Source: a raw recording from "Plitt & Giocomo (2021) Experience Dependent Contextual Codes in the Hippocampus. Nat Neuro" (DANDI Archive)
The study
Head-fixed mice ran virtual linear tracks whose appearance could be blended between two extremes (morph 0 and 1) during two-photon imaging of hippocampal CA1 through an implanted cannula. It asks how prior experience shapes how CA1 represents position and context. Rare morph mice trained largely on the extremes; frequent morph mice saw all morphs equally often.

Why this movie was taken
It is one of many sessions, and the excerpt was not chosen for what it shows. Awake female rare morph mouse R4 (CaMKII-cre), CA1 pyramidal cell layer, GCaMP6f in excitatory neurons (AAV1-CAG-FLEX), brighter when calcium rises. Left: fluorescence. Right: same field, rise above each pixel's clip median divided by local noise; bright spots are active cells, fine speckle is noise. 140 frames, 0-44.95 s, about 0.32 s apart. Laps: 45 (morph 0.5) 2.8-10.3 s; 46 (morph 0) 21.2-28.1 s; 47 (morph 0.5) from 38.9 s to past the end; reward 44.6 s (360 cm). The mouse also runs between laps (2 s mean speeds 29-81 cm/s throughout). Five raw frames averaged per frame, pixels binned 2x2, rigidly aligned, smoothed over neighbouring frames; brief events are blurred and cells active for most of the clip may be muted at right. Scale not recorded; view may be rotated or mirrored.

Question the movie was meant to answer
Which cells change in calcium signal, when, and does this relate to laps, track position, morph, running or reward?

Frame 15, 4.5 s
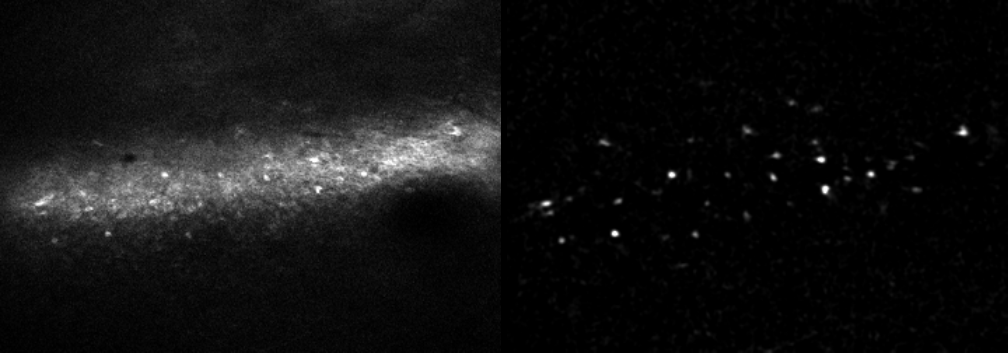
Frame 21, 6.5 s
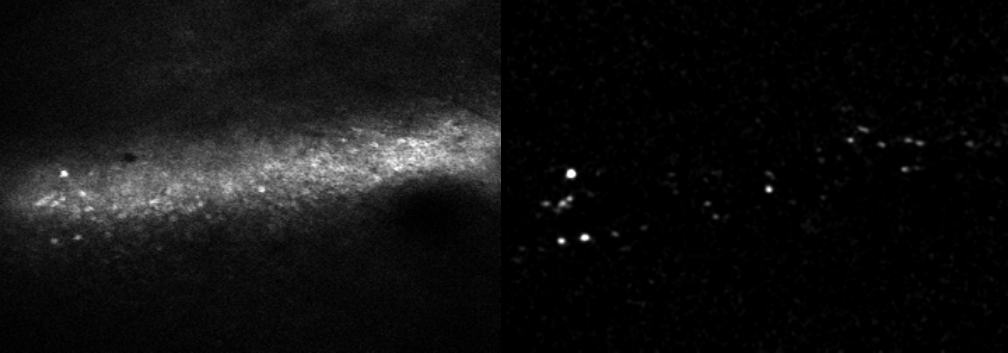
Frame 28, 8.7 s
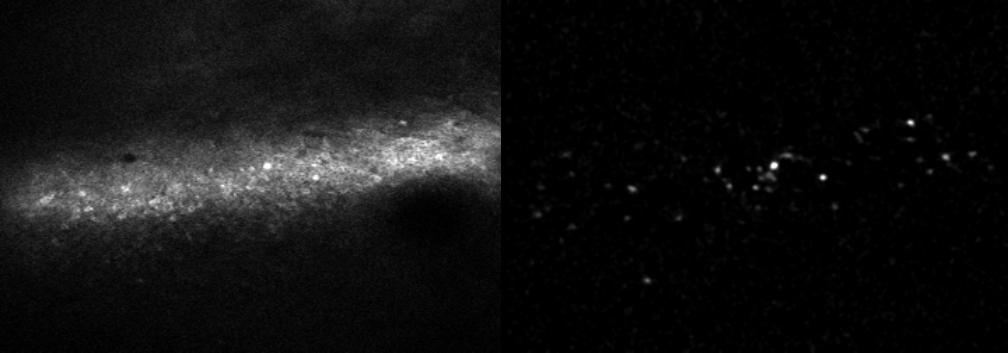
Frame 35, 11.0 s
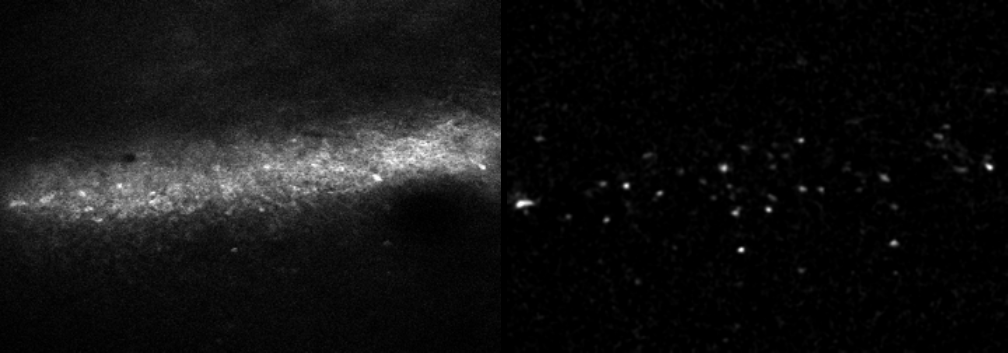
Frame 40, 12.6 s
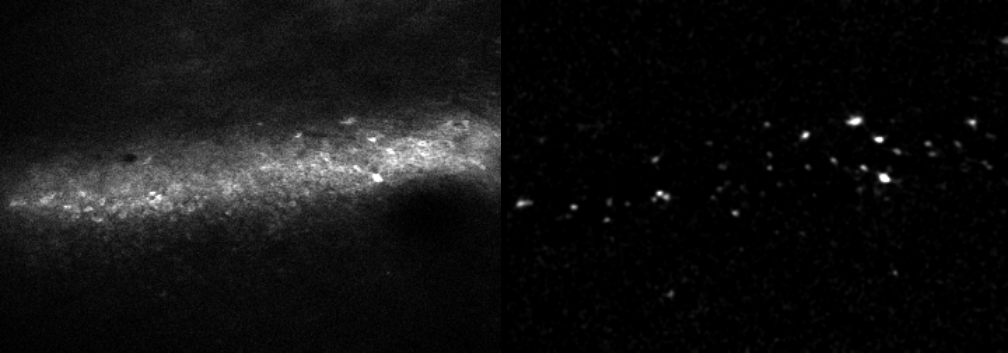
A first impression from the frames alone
On-track and between-lap activity use largely separate CA1 populations although the mouse runs in both. Seen: cells strong on laps are mostly silent between laps and vice versa. My summary counted only 8 of about 240 sources strong in both, against about 39 expected by chance. The mouse runs throughout, so a rest/run switch does not explain it. Known: CA1 remaps when the environment changes. Inference: the network treats the between-lap period as a separate context with its own active population, not as a lapse in coding. Caveat: cells active for most of the clip are muted in the normalised view, which could hide generalists.

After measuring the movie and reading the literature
Different CA1 cells on track and between laps
In three recordings from two running mice, fewer hippocampal cells than expected by chance were active both on the virtual track and in the roughly 11 s gaps between laps, but this separation could not be told apart from that between distant places on the track itself.

Two tests the claim needs could not be run: separation over the whole session on alternate laps, and what the screen showed in the gaps. One test that could be run came out against a special divide: lap-gap separation cannot be distinguished from that between distant places on the track (ratio 0.80, interval 0.47-1.49, 226 cells in three recordings).

What is seen is firm but limited. CA1 cells fire sparsely: 151 of 238 sources have one detected transient in 45 s. At z>6, 56 sources are strong both on and off the track, against 96±6 after shifting each trace. The deficit repeats in 2 of 2 other recordings with long gaps, making 3 of 3 from two mice. Movies with almost no gap cannot test it; sham labels there give z from -2.1 to +0.5, though arbitrary alignments reach -3.5. Restricting to two complete cycles weakens it to z -3.0 and -2.0. Speed, reward, brightness, motion and display do not account for it, and averaging would blur the boundary rather than create it.

Is the gap its own context? Partly supported. A cell active in one gap returns in the next more often than a cell active only on the preceding lap does: 14 of 71 against 3 of 70, and 29 of 67 against 3 of 55. Yet the raw overlap of the two gaps is at or only slightly above chance (14 vs 16.4; 29 vs 22.2), most selective cells were silent in the second cycle (98 of 136; 67 of 113), and held-out preference exceeds a shift null only moderately. The simplest account is sparse firing tied to position and visual state, the gap supplying further states. Whether darkness, missing cues or an inferred context selects the gap cells is untested. That these gaps are timeouts is inferred from their following unrewarded laps.

The remaining lead concerns order. Track cells return at their usual moment (1.32 s offset, chance 2.49, 30 repeats), whereas gap cells do not detectably do so by time, distance or speed (3.76 s, chance 3.96, 43 repeats). This is one mouse and two gap pairs, and chance repeats would also lack order.

The source paper could not be read. The nearest paper opened, PMC11964937, already shows the dark between-trial period as its own state, and PMC13228374 shows separate light and dark maps. The segregation is a new case of a known kind; only the order contrast might be new.

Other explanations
1. Sparse single-transient cells make any split look separate. 151 of 238 sources have one event. Explains part, but shifts that keep each cell's transients leave the deficit. As sole cause about 0.1.
2. The gap is just further positions in one repeating lap-gap sequence. For: separation not distinguishable from distant track positions (LG/DP 0.80, 0.47-1.49). Against: no timing repeat found in gaps. About 0.3.
3. A separate context ensemble (the reader's reading). For: gap 2 membership is predicted by gap 1 rather than by the lap. Against: rival 2's evidence; raw gap1-gap2 overlap not above chance in the main movie (14 vs 16.4, P=0.84), above it in rec_15970525 only at z>6 (29 vs 22.2, P=0.026) and not at z>8 (16 vs 16.9, P=0.67). About 0.3, compatible with the best explanation.
4. Direct drive by screen content rather than inferred context. Not separable here; about 0.4 and overlapping 3.
5. Speed, reward or licking. Speeds similar; laps 45 and 46 unrewarded, no lick bouts listed. Below 0.05.
6. Display, averaging, excerpt or motion. The raw left panel shows it, shifts are under 1 px, and averaging to 0.32 s with smoothing would add, not remove, overlap at boundaries. The short excerpt does hide repeats and limits every count. As cause, below 0.05.

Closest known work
Nearest opened: PMC11964937 (Sun et al., Nature 2025; passages). Two-photon CA1 imaging on virtual tracks with a 2 s dark 'teleport' between trials; population trajectories include the dark period, first as a spoke, later closing a ring, with decorrelated 'state cells'. Same: a between-trial dark period with its own activity. Different: short gap, embedding analysis; no cell-overlap count or gap order test in the passages read.
PMC13228374 (preprint 2026; passages opened): distinct, reversible CA1 maps in light and dark on a real track, also with matched running. Same: visual condition changes the active map during equal running. Different: texture cues; position is still decoded in the dark.
PMC5321734 (abstract only): landmark-tied cells deeper in CA1; no depth difference seen here.
PMC10712950, PMC12712063 (abstracts only): time and distance coding; no such locking was detected in these gaps.
Left as possibly new: only the contrast between gap cells returning without fixed order and ordered track cells in the same minutes.

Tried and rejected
Independence expectation replaced by circular shifts. Fisher test on held-out preference replaced by a shift null, which weakened it. Block ratios for gap halves (0.72, 0.82) point to some early-late difference; I give them little weight because joining blocks cuts transients and lap decay spills into early gap, and onset pairs show no order. Depth split and tonic generalists not found. Matching cells between the two R4 recordings not attempted, as the fields look different. Not possible here: whole-session alternate-lap test, deconvolution, screen state.

